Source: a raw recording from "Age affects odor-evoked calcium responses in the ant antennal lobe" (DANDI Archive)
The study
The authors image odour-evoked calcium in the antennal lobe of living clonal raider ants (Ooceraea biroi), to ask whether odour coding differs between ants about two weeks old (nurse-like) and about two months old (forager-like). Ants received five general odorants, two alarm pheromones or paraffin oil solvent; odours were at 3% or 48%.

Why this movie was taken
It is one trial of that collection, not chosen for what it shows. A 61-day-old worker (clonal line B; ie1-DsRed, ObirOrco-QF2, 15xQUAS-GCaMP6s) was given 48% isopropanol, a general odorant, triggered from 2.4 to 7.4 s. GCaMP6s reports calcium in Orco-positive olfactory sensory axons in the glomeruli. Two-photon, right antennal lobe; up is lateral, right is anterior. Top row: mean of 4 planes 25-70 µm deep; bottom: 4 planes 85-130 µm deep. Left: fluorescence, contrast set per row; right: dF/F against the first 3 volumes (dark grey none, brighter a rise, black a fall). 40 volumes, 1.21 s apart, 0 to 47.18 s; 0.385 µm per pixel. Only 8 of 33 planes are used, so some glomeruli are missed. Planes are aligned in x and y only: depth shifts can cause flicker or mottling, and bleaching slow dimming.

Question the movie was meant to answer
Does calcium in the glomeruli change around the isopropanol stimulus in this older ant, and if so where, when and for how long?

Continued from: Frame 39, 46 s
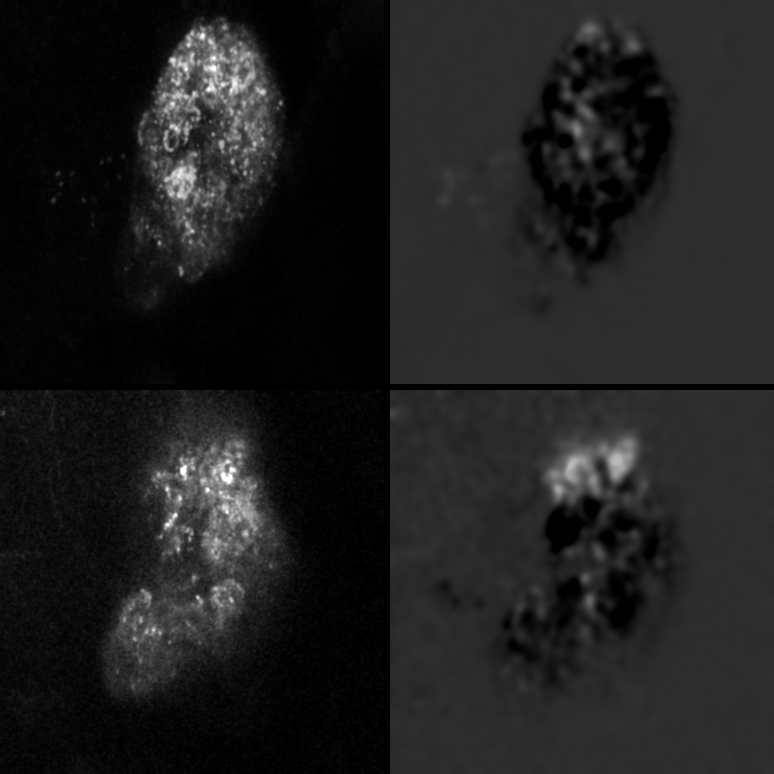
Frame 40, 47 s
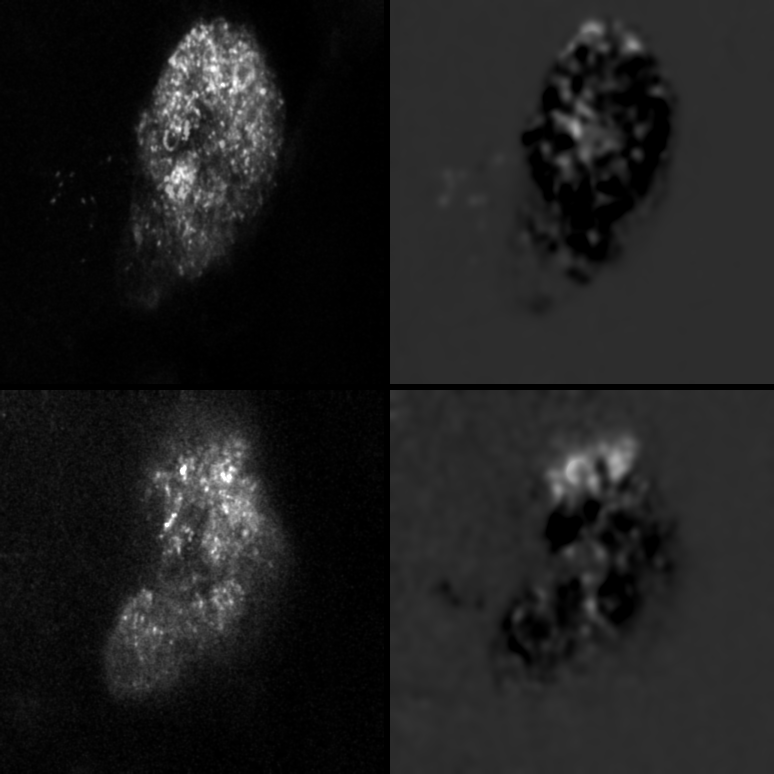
The antennal lobe stays in its offset position in this last volume, with no third jolt and no new odour input some 40 s after isopropanol ended. The deep lateral terminals stay raised and the posterior hole stays dark, with the rise dimming only slightly at its anterior end. Superficial terminals stay mostly below baseline, with the weak rise in and beside the unlabelled gap. A pattern that largely survives the recoil fits a lasting depth or tilt offset, perhaps with bleaching, better than ongoing firing. The superficial terminals look still less like their starting pattern, the deep compact glomerulus again loses its crisp outline and the dips in the medial lobe rearrange, so small wobble probably continues.

Over the whole trial, the best candidate for an isopropanol response is the rise in superficial posterolateral terminals, which began during the pulse, peaked near 8 s at about 20% and waned to baseline by about 22-25 s. A broader deep rise, strongest anterolaterally, peaked at 8-10 s and faded over much the same time, so it is probably odour input too, though depth shifts blur its extent. Given how readily this brain moves, repeat trials matter, and glomeruli in unsampled planes could still have responded.

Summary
Orco-positive neurons in the antenna send odour-driven spikes to axon terminals in the antennal lobe, where GCaMP6s reports calcium as input to glomeruli. At baseline (0 s) the terminals show resting fluorescence, brightest in compact glomeruli.

Isopropanol arrives from 2.4 to 7.4 s. A superficial posterolateral group of terminals rises by about 15% at 6 s and 20% at 8 s, falls below half of that by 15 s and reaches baseline by about 22-25 s, consistent with weak receptor input. A broader deep rise starts at 7 s, reaches about 25% anterolaterally at 8-10 s and fades in parallel there. A neurite outside the lobe appears at 5 s, peaks at 6-7 s and decays smoothly, almost to nothing by 21 s.

Later changes mostly reflect brain movement. Deep lateral terminals switch between rise and fall from 23 s, and the brain jolts by about 8 µm at 40 and 45 s, each time recoiling within one volume, probably through muscle contraction. At 47 s it remains offset from its starting depth, perhaps also bleached.

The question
The movie answers this largely, but for one trial. Calcium probably rises in a superficial posterolateral group, up to nearly 30 µm across and so probably several glomeruli, lateral to the unlabelled gap. The rise starts during the pulse (6 s), peaks near 8 s and lasts roughly 16-19 s. A repeat 48% isopropanol trial in the same ant shows a similar rise in much the same place and time, which supports it. The deep rise, strongest anterolaterally from 7 s, is probably odour input as well: the deep tissue looks much the same at 0, 6 and 23 s, when the rise is small or absent. Its middle part, and a smaller superficial medial rise, are less certain because depth shifts overlap them. No strong, lobe-wide activation is clear. Movement-related mottling at 33, 41 and 47 s means those frames cannot establish a late response. No solvent trial was compared, other ants differ, and unsampled planes may hold more responses.

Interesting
1. A branching neurite posterior to the lobe lights up by 5 s, before the glomeruli rise at 6 s, and decays along its whole length with a time constant near 4 s. Posterior fibres also brighten at about 5 s in the repeat trial, in another ant given 48% isopropanol whose glomeruli barely responded, and in an ant given 3%. I am fairly confident of a stimulus-linked calcium rise, but not that odour causes it; airflow or arousal could. Solvent and clean-air trials using all 33 planes, with the labelled cell traced, would test this.

2. The brain jolts at 40 and 45 s and recoils each time. Recurrent head or gut contraction is a plausible cause, perhaps tied to behaviour. Similar jolts occur in this ant's ethylpyrazine trial, including one before the odour, so isopropanol is not needed. I am confident of the movement but not of its source. Simultaneous video of mouthparts and antennae, or muscle recordings, would help.

3. Terminals outline a ring lateral to the superficial compact glomerulus (33, 41 and 47 s). Sensory axons may occupy a glomerular shell around a core with fewer of them, as in honeybees, where receptor axons branch mainly in the outer parts of glomeruli (PMC4148592). The ring is clear, but this interpretation is only moderately likely. High-resolution stacks with a synaptic counterstain and labelled projection neurons would test it.

